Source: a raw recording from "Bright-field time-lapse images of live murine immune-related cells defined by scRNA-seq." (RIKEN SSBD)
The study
The depositors filmed single live mouse cells, isolated each with an automated cell picker and profiled it by single-cell RNA sequencing, which gave its type. One set covers three cell lines (T cell, leukemia, hematopoietic progenitor); the other covers primary peripheral blood mononuclear cells (CD4+ T, CD8+ T and B cells).

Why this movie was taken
It is one of many in the collection, which pairs label-free images of individual cells with a sequencing-based type; it was not chosen for any event and may be uneventful. It shows one primary blood CD4+ T cell. No treatment, stimulus or control is recorded; mouse strain, medium, temperature and substrate are unknown. Greyscale bright field, one focal plane, Nikon Ti2-E, 20x objective; brightness is optical contrast and depends on focus, not a reporter. 30 frames, 1 min apart, 0 to 29 min. Single panel, 32 x 32 µm crop, enlarged 4x from 100 x 100 pixels (0.08 µm per pixel as shown), so fine detail is limited. Contrast is fixed; no frames were dropped or averaged. The crop appears re-centred on the cell in each frame (inferred), so travel across the dish cannot be read.

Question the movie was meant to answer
What do the shape, size and optical texture of this cell look like over 29 min, and do they change?

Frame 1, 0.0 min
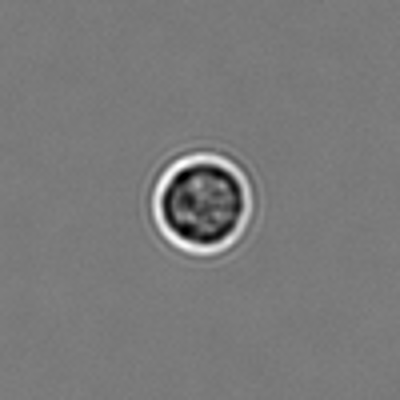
This is a single CD4+ T cell from mouse blood, typed by sequencing. In cells of this kind, a nucleus packed with condensed chromatin fills most of the volume. Around it lies a thin shell of cytoplasm with a few mitochondria and the centrosome, bounded by cortical actin tethered to the membrane by ERM proteins. In the body, such cells circulate as near-spheres held in shape by cortical tension. Chemokine or antigen-receptor signals then loosen that cortex, letting the cell polarise, crawl and, if activated, grow over many hours. No stimulus is recorded here, so the movie asks how steady an isolated cell's form and texture are over half an hour.

At the start the T cell is rounded and unpolarised: its outline is almost circular, with no lamellipodium, uropod or bleb resolved. It measures roughly 6.5 to 8 µm across, depending on where its edge lies within the diffraction fringe, which fits a small, probably resting lymphocyte, though size alone cannot establish that. The smooth, sharply refracting boundary suggests an intact membrane. The patchy interior probably combines chromatin clumps with overlying organelles, but a single focal plane cannot separate them. Roundness could also reflect weak adhesion or cool medium rather than quiescence.

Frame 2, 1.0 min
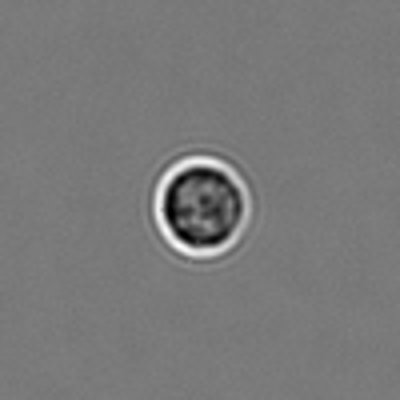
The T cell is carried about 11 µm across the field while staying rounded and unpolarised, and its interior is seen in a new arrangement. The crop follows the cell, but a faint fixed pattern in the background slides past it, which reveals the travel. Crawling T cells cover that distance too (on average more than 10 µm/min in lymph nodes, PMC4865483), but they polarise to do so. This cell has no front or rear, so passive drift with the medium is likelier. A round B cell filmed on the same plate drifts the same way, while an attached T cell there stays put. The T cell's diameter and outline barely change, and a slight flattening along one side is too small to call the start of polarisation.

Inside, the dark patch that lay off-centre near one edge is no longer there. A compact dark spot now sits near the middle, with broader patches beside it, but one minute's gap does not show whether any of these is the same structure. The simplest explanation is probably that a loose, drifting, near-spherical cell rolled or tilted, bringing different chromatin clumps and organelles into the focal plane. Nuclear rotation, organelle transport on microtubules or a small focus shift could contribute. Wholesale chromatin remodelling is less likely at this speed.

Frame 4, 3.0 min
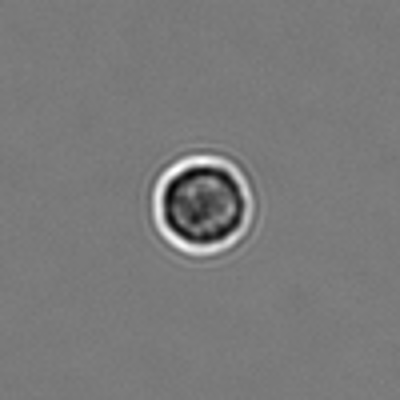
The T cell keeps drifting, at 9 to 10 µm per minute, and holds its projected area and rounded form while its interior keeps changing, so the first rearrangement was not a one-off. The central dark spot gives way at 2 min to a short dark bar with a separate patch near the edge, then at 3 min to a diffuse dark area just off-centre. No feature can be followed securely between frames.

The boundary fringe stays similar throughout, which makes focus drift a weaker explanation. The pattern does not simply turn in the plane, so out-of-plane tumbling remains plausible. For a free sphere this small in water, thermal motion alone would turn it by roughly 40° about each axis per minute, less if it touches the dish, and rolling as it is carried along could add more. Motor-driven organelle movement or nuclear rotation could contribute too.

The earlier flattening is gone by 2 min, and the faintly angular outline at 3 min is equally slight. These may be small cortical fluctuations or changing views of an imperfect sphere, with no sustained front or rear forming.

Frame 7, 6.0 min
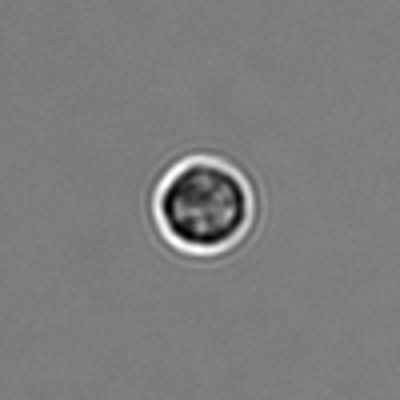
The T cell stays rounded, with its projected area steady, and its interior is briefly seen to turn as one piece. The pattern changes from 3 to 4 min, when a dense spot appears against the inner edge, and again by 5 min. From 5 to 6 min almost the whole pattern persists, including a broad dark area in one half and a small bright spot near the opposite edge, but it is rotated by about 10° in the plane. That coherent turn fits rotation of the whole cell, or of its large nucleus, better than organelles moving separately. The cell still travels about 4 µm in that minute, so it slid or floated along then with little rolling.

At 6 min the outline is faintly angular, with two flattened stretches meeting at a blunt corner. A milder bend at 5 min would be carried to about that place by the same 10° turn, so a fixed irregularity of an imperfect sphere is at least as likely as a new shift in actomyosin tension or membrane-cortex attachment. The deformation is close to the resolution limit, and no protrusion or uropod accompanies it, so it is not yet evidence of polarisation.

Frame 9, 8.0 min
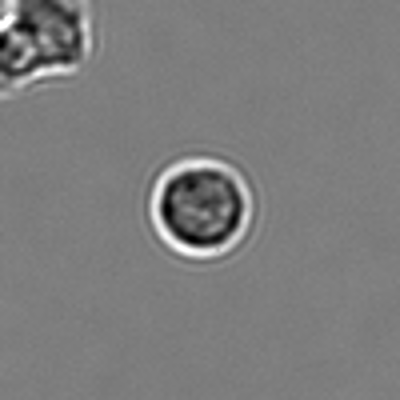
The T cell all but stops drifting, moving only about 2 µm from 7 to 8 min, and stays round to within about 8%, with no front or rear. The blunt corner at 6 min softens by 7 min, when the outline is slightly oval. At 8 min the cell is still about as oval, with a flattened stretch on one side. These small shape changes could be fluctuations in cortical tension or changing views of an imperfect sphere.

The interior changes view from 6 to 7 min, so its partial pause ends. From 7 to 8 min much of the pattern is again recognisable, turned by about 16° in the plane, including a pale area near one side. A compact dark spot near one edge at 7 min is missing from the turned pattern, and another has appeared near the opposite edge about 3 µm away. They are probably different structures exchanged by a small tilt, though organelle movement could contribute.

At 8 min an irregular neighbour, a spread cell or a clump, comes within about 11 µm. The T cell was almost still and heading away from it, so the neighbour did the approaching, covering at least about 7 µm in that minute. It probably crawled, as large irregular cells on this plate can, though it could have been carried. They do not touch, and the T cell shows no visible response.

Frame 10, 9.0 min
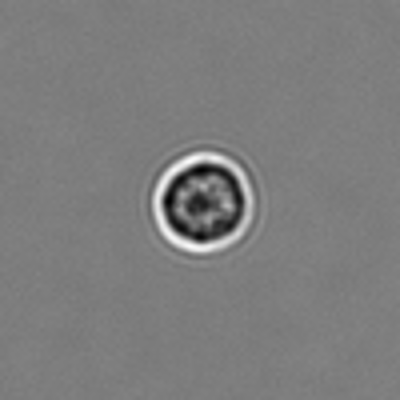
The T cell drifts on by about 4.5 µm and stays unpolarised, with its projected area steady and its outline still faintly angular: a flattened stretch meets a blunt corner. Like the corner at 6 min, this is probably a minor fluctuation in cortical tension or a new view of an imperfect sphere, since no protrusion accompanies it.

The interior is rearranged once more: the dense spot near the edge is gone, and a broad dark patch lies near the middle, ringed by paler patches. Tumbling could bring an off-axis chromatin clump or organelle cluster into line with the centre, but internal movement would look similar.

The neighbour is already out of view. The T cell's own drift would have left part of it showing, so unless it retracted, it moved off by at least a further 4 µm in the minute. The smooth continuation of the background drift also shows that the crop stayed with the same T cell. The brief proximity left no evident activation-like change.

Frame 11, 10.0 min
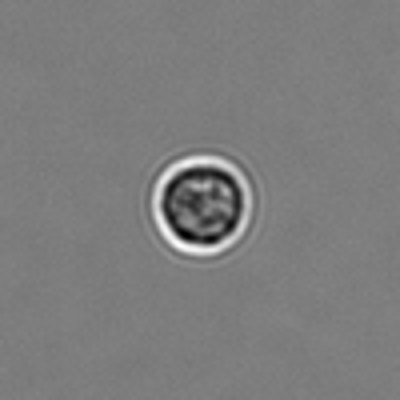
The T cell keeps its projected area and relaxes towards a rounder form, losing most of the angularity seen at 9 min, although one short stretch of its edge remains slightly flattened. As before, the cortex shows small, short-lived deformations without building a protrusion or a lasting front and rear.

The interior changes less completely than in most earlier steps. The central dark patch becomes paler and more irregular but stays close to the middle, while a paler area and a small dark spot beyond it keep roughly their places. A second dark patch is now distinct between the centre and the edge. It may be the one nearer the edge at 9 min, moved inward by about 1 µm, or a different structure coming into focus. A modest tilt would fit this partial continuity, but the unequal shifts leave room for organelle movement around the nucleus. With no neighbour in view, no delayed response to the earlier proximity is evident.

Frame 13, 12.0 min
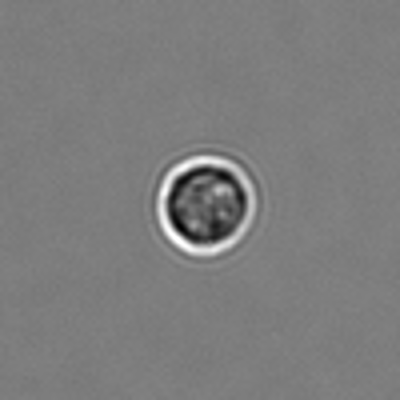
The T cell, still carried along at 4 to 5 µm per minute, turns by about 50° in the plane between 10 and 11 min: most of the interior pattern reappears rotated by that amount, while the dark patch just off-centre moves little because it lies near the axis. A coherent turn of this kind fits a loose cell rotating, or its large nucleus turning inside it, better than separate organelle movements. By 12 min the pattern can no longer be matched by any in-plane turn. The middle is more even, with a pale spot towards one side and a dark patch near the edge. An out-of-plane tumble may have carried the central clump out of view, though organelle movement or a small change in the cell's height could contribute.

The cell stays unpolarised, with its projected area steady, while slight deformations appear at different places on its outline. At 11 min one side has a short flattened stretch with a barely resolved dent. By 12 min that side has rounded out, and faint flattening lies on the opposite side and along another part of the edge. A migrating T cell would keep one front and rear, so this wandering fits an imperfect sphere turning, or brief local changes in cortical tension, better than polarisation.

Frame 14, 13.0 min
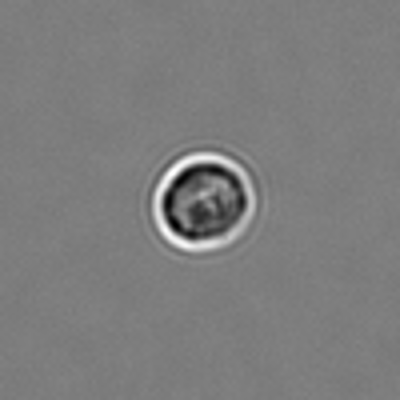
The T cell becomes clearly oval, its strongest departure from roundness so far. It is roughly 10 to 13% longer than wide, with a broad flattened stretch on one side and a fainter one facing it, and its projected area changes by only about 2%. The cell is therefore being reshaped or turned, with no sign of swelling or shrinking. Its drift has also picked up, to nearly 8 µm per minute, but the long axis is not drawn out into a front or rear.

The boundary fringe is weaker along the flattened stretch and shows a barely resolved dent. The membrane there probably slopes more gently or sits at a different height, as a local change in cortical tension or a tilted, imperfect sphere would produce. No protrusion forms on the opposite side, so this is not yet polarisation.

The interior rearranges again: the pale spot and the dark patch near the edge give way to a dark patch just off-centre beside a pale streak. Because outline and interior change together, out-of-plane rotation could explain both, although deformation could also displace the nucleus and organelles.

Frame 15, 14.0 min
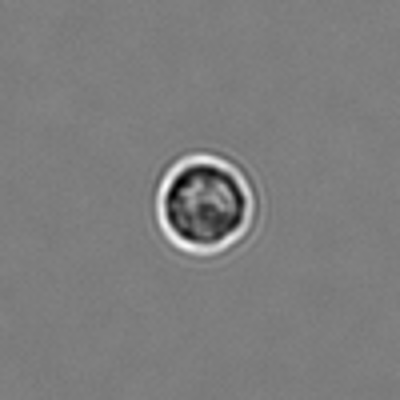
The T cell recovers most of its roundness, so the oval shape at 13 min was another short-lived departure rather than the start of a stable long axis. It shortens slightly along that axis, while its projected area changes by no more than a few percent, too little to show a volume change. The broad flattened stretch shrinks to a small dent on the same side, where the boundary fringe regains strength. The cortex there has probably begun to spring back under tension, bringing the membrane nearer the cell's widest outline.

The dent's unchanged position, and a dark patch that stays just off-centre within about 0.5 µm if it is the same structure, argue against a large turn over this minute. The pale streak, however, gives way to a branched pale area on one side and curved pale bands on another. A small tilt, or organelles shifting around a nearly stationary nucleus, could produce this mixture. No protrusion or uropod forms beside the dent.

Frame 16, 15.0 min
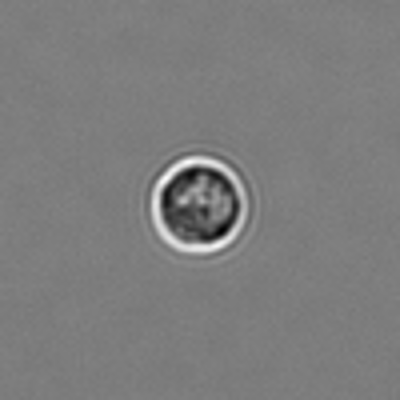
The T cell turns slightly in the plane and its outline evens out, so the deformation seen at 13 and 14 min is nearly gone within about two minutes. The outline is close to circular, with projected area unchanged within measurement error. Faint flattening remains along a short stretch next to the former dent and another roughly opposite. The interior pattern of 14 min is recognisable again at 15 min, turned by about 24°, and the flattened stretch lies farther round the edge in the same direction. The remnant of the dent may therefore have been carried round with the cell, while elastic recoil under cortical tension, or a small tilt, made it shallower.

The same turn accounts for much of the interior change. The off-centre dark patch, close to the axis, shrinks to a compact spot in nearly the same place, if it is the same structure, and pale areas stay on the same two sides but change shape. A dense patch now lies against the inner edge where the dent was. It was probably already near that edge and turned into place, so contents need not have flowed back as the side rounded out. No front or rear develops.

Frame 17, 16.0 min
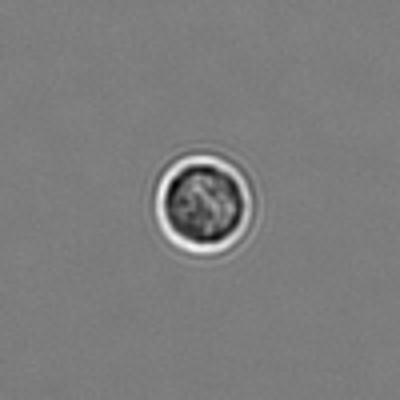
The T cell stays rounded and unpolarised, with diameter and projected area unchanged within error, while its interior takes on a finer, more even texture. The dense patch against the edge at the former dent thins out within a minute, which fits a tilt that brought it only briefly into focus better than lasting settlement of contents there. The central spot is no longer distinct. Instead, a narrow pale streak runs obliquely across the middle, with several small dark spots mostly to one side of it.

These could be chromatin clumps and organelles seen from another angle, or organelles redistributed around the nucleus. The boundary fringe is about as strong as before, so a large focus change is unlikely, although a slight one could soften the interior.

A faint flattening now marks the cortex about a quarter-turn from the old dent. At most a small in-plane turn of the interior is visible, too little to carry the dent that far, so this is probably another small local fluctuation in tension or a new view of an imperfect sphere.

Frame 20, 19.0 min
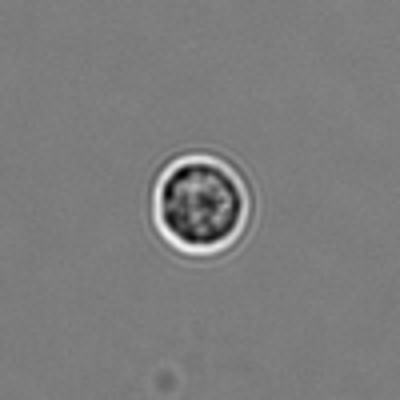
The T cell stays round and unpolarised through 18 min, drifting 6 to 9 µm per minute, then its outline flattens along one side by 19 min, with a blunt bend at one end of the flat stretch. Fainter flattening lies roughly opposite. Its diameter and projected area stay the same within error, and no protrusion forms, so this resembles the earlier short-lived changes in cortical tension or views of an imperfect sphere.

The fine texture at 16 min does not last. At 17 min a branched pale area crosses the middle at about 70° to the earlier streak, and the small irregularities of the outline shift round by a similar angle, so this step is probably a turn of the whole cell that carried the streak with it. At 18 min the interior is smoother, with a dense patch at one edge. By 19 min it is coarser and more contrasted, with a dark central area. Dense material remains near that edge but is now in two patches, so a moderate tilt or organelle movement fits better than a complete turnover. The boundary fringe changes little, though a slight height change could sharpen the texture. Such reversible changes are not evidence of chromatin remodelling or activation.

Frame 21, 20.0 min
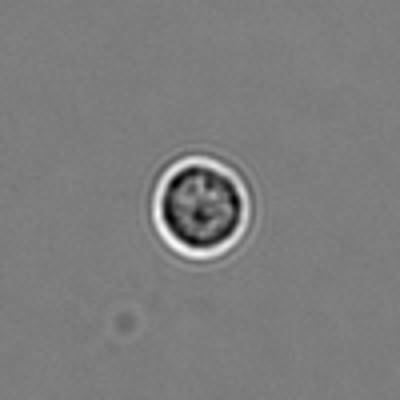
The T cell rounds out the side that was flat at 19 min, while its cortex bends inward more clearly on the roughly opposite side, where flattening had been faint and a small dent now shows. The cell is perhaps 5-10% longer than wide, as it was at 19 min, and its projected area is unchanged within error. A whole-cell turn in the plane would not deepen one flat stretch while erasing the other, so separate local changes in cortical tension, or a tilt of an imperfect sphere, fit better. No protrusion or uropod forms.

The interior changes only partly. A compact dark spot lies just off-centre, about 1 µm from the earlier central dark area if they are the same structure. Dense material persists against the once-flat side but is reduced, and new dark patches appear close to the dent and farther along the edge. The dent may have displaced nearby organelles or nuclear contents, but a tilt could equally bring them into focus.

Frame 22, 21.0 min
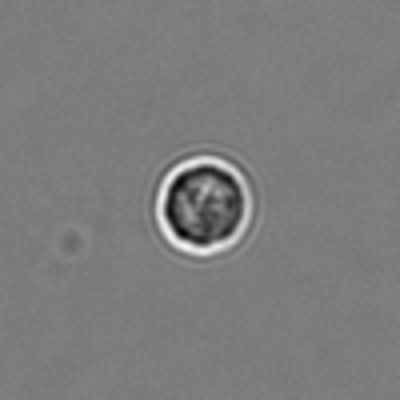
The T cell is still being carried across the field, about 8 µm in this minute and 6 µm in the one before. A small out-of-focus particle, perhaps a platelet or debris, seems to move by that much, but it keeps its place against the faint background pattern, so it is the T cell that travels past it. Without a front or rear, the cell is more likely drifting with the medium than crawling.

The dent that had deepened by 20 min is gone. The cell remains very slightly longer than wide, but along a different axis, with projected area unchanged within a few percent. Elastic recoil under cortical tension would remove a dent this quickly, and so would a turn that carried it out of profile. Faint bends now flank a blunt stretch roughly opposite the former dent, but no protrusion or uropod forms.

The dark patch beside the dent disappears with it, so either local deformation or a tilt could have put it there. The compact central spot gives way to a diffuse dark area reaching toward the blunt side, next to branched pale streaks. A dense patch near another edge persists in almost the same place but fades, which again favours a modest tilt or organelle movement over a large in-plane turn.

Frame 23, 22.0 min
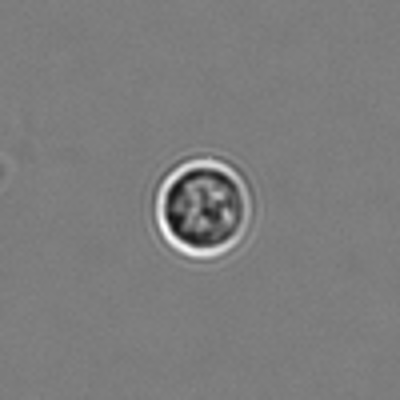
The T cell's cortex rounds up again, smoothing out the blunt stretch and its flanking bends within a minute. The cell shortens by only about 3% along its longer axis, with width and projected area unchanged within error. That stretch was therefore not a developing uropod, and its quick loss fits recoil under cortical tension or a small tilt.

The interior becomes more contrasted and largely rearranged. The diffuse dark area gives way to a compact dark spot just off-centre, joined to a narrow dark band, and dense material thickens against one edge. A dark patch near the opposite edge may persist, but now two pale spots flank it. The boundary fringe is weaker on that side, so a tilt or slight height change could have brought different chromatin clumps and organelles into focus, although internal movement could contribute.

A tiny bump at the edge is too near the resolution limit to call a protrusion.

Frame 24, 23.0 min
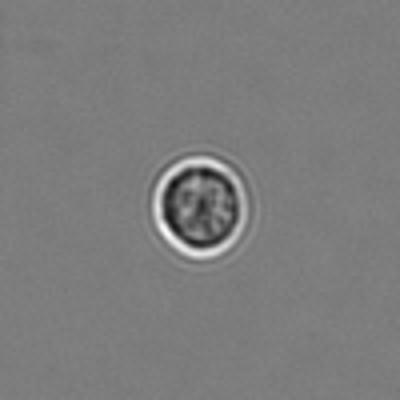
The T cell loses a little of its roundness again as its cortex flattens along the side where dense material had gathered at 22 min, with fainter flattening roughly opposite. It is now about 5-8% longer than wide, with projected area unchanged within error. Flattening on two facing sides could come from local shifts in cortical tension, or from an imperfect sphere turning to show a narrower profile. Neither end extends a protrusion, and the tiny bump at 22 min is gone, so it was not a growing one.

The interior becomes less contrasted. The dense patch thins into a more even dark rim and the two pale spots disappear, while a dark area stays just off-centre, within about 0.5 µm if it is the same structure, but is now elongated. Flattening may have pushed organelles or nuclear contents aside, although a modest tilt could explain both changes. The quick loss of the higher contrast at 22 min favours a passing change of view over chromatin remodelling.

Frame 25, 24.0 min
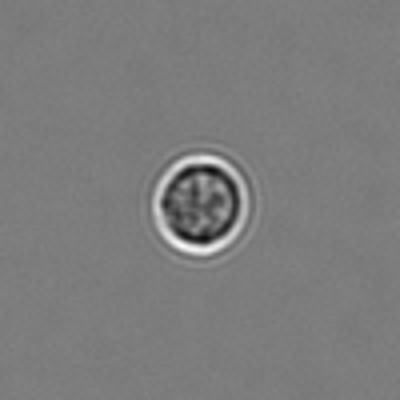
The T cell regains some roundness as its cortex fills out the side flattened at 23 min. Its length exceeds its width by about 5%, down from nearly 10%, and its projected area is unchanged within error. Fainter straight stretches now lie about a quarter-turn away, meeting the rest of the edge at blunt bends. Cortical tension may be relaxing in one place while shifting in another, or an imperfect sphere may have turned; neither bend becomes a protrusion or uropod.

The interior is largely rearranged. The elongated central dark area gives way to a short dark bar to one side and a broader patch opposite, with pale areas between. The dark rim thins on the once-flat side, except for a compact spot at one bend. This does not match a simple in-plane rotation. If flattening had pushed contents aside, its recovery could let them move back, but out-of-plane tumbling explains both changes at least as well.

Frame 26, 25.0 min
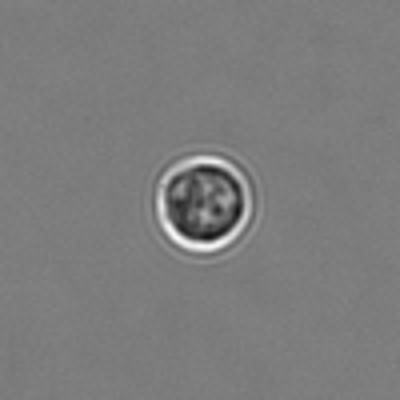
The T cell's slight elongation does not vanish but changes direction: its former long axis shortens by about 4% while the axis across it lengthens by about 3%, leaving it some 5% out of round. A shape fixed in an imperfect sphere would do this on turning, as would cortical tension easing in one direction and rising in another. The projected area drops by about 4%, which is too close to measurement error in a single step to indicate shrinkage. The earlier blunt bends soften, but one shoulder of the cortex now flattens, with a tiny break in the boundary fringe at one end. That could be a small membrane fold, a local slackening of cortical tension or an imperfect sphere seen from a new angle; it is too small to call a bleb or protrusion.

The interior changes only partly. The short dark bar may persist as a longer band, while the broader patch opposite gives way to a compact dark spot about 1 µm away and a fainter patch. The dense spot at the former bend is gone, with a diffuse dark area farther in. A modest tilt could account for this, although chromatin clumps or organelles shifting separately would look similar.

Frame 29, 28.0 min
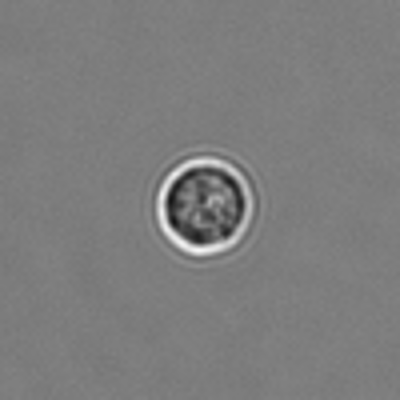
The T cell stays rounded and unpolarised over these three minutes, though it drifts 9 to 10 µm in each, while small deformations come and go at different places on its outline. The tiny break in the boundary fringe at 25 min is gone by 26 min, so it was not a growing bleb. At 26 min the cell is about 6% longer than wide, with a blunt bend at a new site. By 27 min the bend smooths out and the elongation roughly halves, leaving two flattened stretches, and at 28 min the cell is about as round, with a small dent near one of them. Projected area is unchanged within error. The sites do not follow one steady rotation, so local changes in cortical tension or irregular tumbling fit better than a forming front and rear.

A dark spot stays within about 1 µm of the centre, if it is the same structure, while dense patches gather along one edge at 27 min and thin out by 28 min. The interior then looks finer, with a hooked pale area near the middle, much as texture became finer at 16 min. That recurrence favours changing views or organelle movement over progressive chromatin remodelling.

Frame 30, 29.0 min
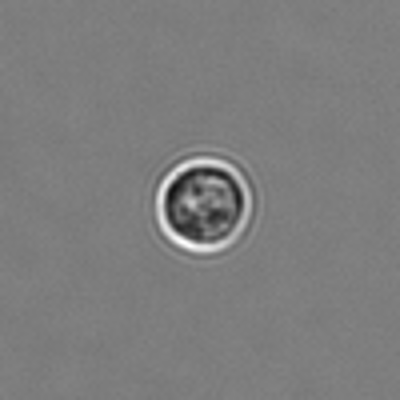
The T cell's outline loses the dent seen at 28 min, and the dense patch beside it disappears too, as happened at 21 min. Slight flattening and a tiny break in the boundary fringe now lie roughly opposite, too small to call a fold or bleb. The cell is still nearly circular.

The interior becomes coarser as the hooked pale area gives way to a bright spot on the other side of centre. A compact dark spot, a broader patch and dense material near one edge may persist, each shifted by less than about 1 µm but not as one in-plane rotation. A modest tilt, or separate organelle movements, would fit.

Over 29 min the cell is carried about 207 µm along a nearly straight path, at 7 µm per minute on average, without ever forming a front or rear. A round B cell on the same plate follows almost the same course, so drift with the medium is far likelier than crawling. It shows no sustained polarity, spreading or growth, only small reversible shape changes and shifting texture; its projected area is about 4% below that of the first ten minutes. That fits a resting, unattached lymphocyte, but cannot prove quiescence or always separate tumbling from internal movement.

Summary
A circulating CD4+ T cell is mostly nucleus, wrapped in thin cytoplasm. From other work, cortical actin under tension, tethered to the membrane by ERM proteins, keeps resting leukocytes rounded until chemoattractants dephosphorylate the ERMs and polarise them (PMC7073024). This cell stayed rounded, about 6 to 8 µm across depending on where its edge is taken, from 0 to 29 min. Yet it moved about 207 µm along a nearly straight path: roughly 10 µm per minute at first, 2 to 5 around 6 to 12 min and 9 to 11 by the end, shown by the fixed background sliding past. It formed no lamellipodium or uropod, so it was probably carried by the medium. Its outline flattened or dented by about 0.1 to 0.2 µm at changing sites; only the oval form at 13 min stood out, and it eased within a minute or two. No lasting bleb was resolved.

The interior changed in most minutes. In some it turned in the plane as one piece: about 10° at 5 to 6 min, 16° at 7 to 8, 50° at 10 to 11 and 24° at 14 to 15. That supports rotation of the whole cell or its nucleus. Elsewhere tumbling probably explains much, but organelle movement or small height changes could contribute. An irregular neighbour moved to within about 11 µm at 8 min and was gone by 9 min, with no visible response.

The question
The movie answers the descriptive question clearly for shape, and partly for size and texture. The cell is near-circular at 0, 15, 22 and 29 min, and faintly angular at 9 min. Most departures from roundness stay below about 8%, the largest being 10 to 13% at 13 min, and all are reversible. No growth or spreading is visible; projected area is about 4% smaller in the last five minutes than in the first ten, but one focal plane gives area, not volume. Texture does change: a central dark patch at 9 min, a pale branched area at 15 min, stronger small-scale contrast at 22 min and a bright off-centre spot at 29 min. Fine texture recurs at 16 and 28 min, so it fluctuates without a clear trend. The movie cannot show what causes each change, or whether the cell was quiescent.

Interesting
1. The cell travelled as fast as a crawling T cell while remaining round. A round B cell on the same plate went about 197 µm in nearly the same direction, while an attached T cell there stayed in place, which points to passive drift (high confidence if they were filmed together, which is not recorded). Tracking inert beads beside cells, with and without an adhesive coating, would confirm it.

2. The interior is rearranged faster than the outline, and at times rotates coherently. Whole-cell rotation is likeliest (moderate confidence), because outline irregularities tended to shift the same way; nuclear rotation or motor-driven transport remains possible. How far the cell drifted in a minute did not clearly predict how much its interior changed, so simple rolling is not shown. Marking the membrane, chromatin and mitochondria in three dimensions every few seconds would separate these.

3. The cell looks about 3% narrower late than early, and its dark inner rim about 20% weaker. The B cell on the same plate shows a similar narrowing and fading, so a shared cause, such as focus drift or evaporating medium, is likelier than a change in this cell alone (moderate confidence); the difference is below one original pixel. Focus-locked volume imaging at controlled osmolarity, beside size-stable beads, would decide.

